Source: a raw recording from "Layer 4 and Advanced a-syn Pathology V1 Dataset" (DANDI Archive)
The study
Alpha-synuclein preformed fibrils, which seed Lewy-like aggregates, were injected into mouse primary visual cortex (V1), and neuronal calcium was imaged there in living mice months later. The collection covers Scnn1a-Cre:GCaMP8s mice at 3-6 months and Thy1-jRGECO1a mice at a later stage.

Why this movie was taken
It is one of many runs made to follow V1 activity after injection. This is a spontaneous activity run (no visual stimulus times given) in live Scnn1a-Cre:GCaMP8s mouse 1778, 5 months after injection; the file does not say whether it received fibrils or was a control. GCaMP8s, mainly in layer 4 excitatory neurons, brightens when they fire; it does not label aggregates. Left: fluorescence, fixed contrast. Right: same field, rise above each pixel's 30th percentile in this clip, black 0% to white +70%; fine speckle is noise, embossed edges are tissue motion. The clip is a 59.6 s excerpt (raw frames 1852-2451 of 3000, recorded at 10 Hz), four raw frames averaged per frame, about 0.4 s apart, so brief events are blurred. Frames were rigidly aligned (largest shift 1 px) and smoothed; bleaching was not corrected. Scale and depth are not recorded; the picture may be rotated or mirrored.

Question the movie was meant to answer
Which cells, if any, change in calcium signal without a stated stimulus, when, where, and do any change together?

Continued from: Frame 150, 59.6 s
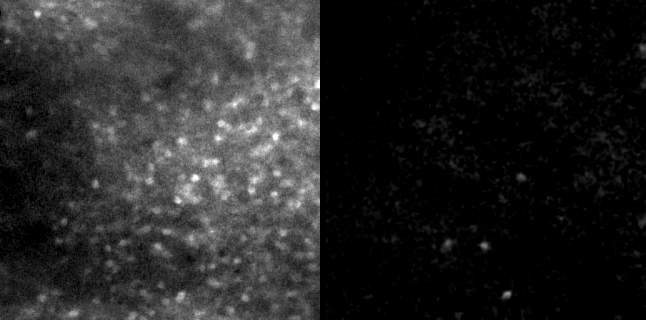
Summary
Layer 4 excitatory neurons in V1 receive thalamic input, excite one another and pass signals to the upper layers. When they spike, calcium enters and GCaMP8s brightens. Without a stated stimulus, small, changing sets of neurons were active. A group below the dense zone and cells at the lower margin were raised at 0 s. About a dozen scattered cells brightened at 7.2-7.6 s, and one low dense-zone soma fired strongly at 17.6-18.4 s. Neighbouring dense-zone cells overlapped at 25.6-32.0 s, a dozen cells across the field at 27.6 s, three or more at 34.8 s, lower-margin cells at 38.4-41.2 s, and a local dense-zone patch at 46.4 s. Signals lasting seconds probably reflect repeated spiking.

From 2.0 s to the end, broad rises of about 10 to 25% recurred irregularly, 1.2 to 4.8 s apart, with troughs between. They involved the dark flank nearly as much, in proportion, as the dense zone, which rules out evenly added stray light. Cell bodies gained only about half the contrast that a pure change in illumination would give, and sideways shifts were small and weakly related, so shared neuropil input probably contributes; focus shift is not excluded. Swings of similar size occur in other clips of this dataset, from this and other mice. Many somata outlasted or ignored these swings. At 59.6 s only a few scattered somata remained active.

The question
The movie answers this partly. Individual somata clearly change: the low dense-zone cell at 18.0 s, lower-field cells at 32.0 s, lower-margin cells at 38.8 s, and scattered somata at 59.6 s. Most spots with a detected rise had only one, but over a third had two or more. Many active cells lie in or below the densely labelled zone, where labelling also makes them easiest to detect. Several change together, including the cells at 7.2-7.6 s and 34.8 s, the lower group at 38.4 s and the touching pair at 55.2 s, but most overlaps are staggered and end cell by cell. Co-activity exceeds shuffled timing, but only just once frames with tissue shift are left out. Somatic onsets are commoner while the shared signal is high, though motion can mimic part of that. Whether the whole network is synchronous is unresolved, because the broad rises may mix neuropil activity with focus change. Treatment is unstated, so the movie shows no fibril effect.

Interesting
1. Neighbouring somata overlap at times (28.8-32.0 s, 55.2 s), yet across the clip nearby cells are no more correlated than distant ones once the surrounding signal is removed, and one of the 55.2 s pair had fired without its partner at 40.4 s. Shared input in particular episodes fits better than a lasting local bond. Confidence is moderate for co-activity and low for connection, since touching bodies can share blurred light. Test with neuropil-corrected 10 Hz traces over the full run and single-cell photostimulation.

2. Broad and somatic signals separate: cells outlast the falls at 15.6 and 38.8 s, while some rises recruit few distinct somata (25.2 s). Neuropil may report input that rarely triggers local spikes; in other V1 recordings neuropil fluctuations are more coherent than cell firing (PMC5519560). Confidence is high for the separation, low to moderate for its cause. Test with a calcium-independent reference fluorophore, pupil and running records, and simultaneous local field potential.

3. Some rises are local, around active clusters at 27.2-28.8 s and around a patch at 46.4 s, with a weaker return lower down at 48.8 s. These could be small recurrent subnetworks. Confidence is moderate for local activity and low for a stable ensemble, since only one of the two sharp somata fired again. Test for recurrence across the full run and across sessions, with volumetric imaging to separate out-of-focus cells.

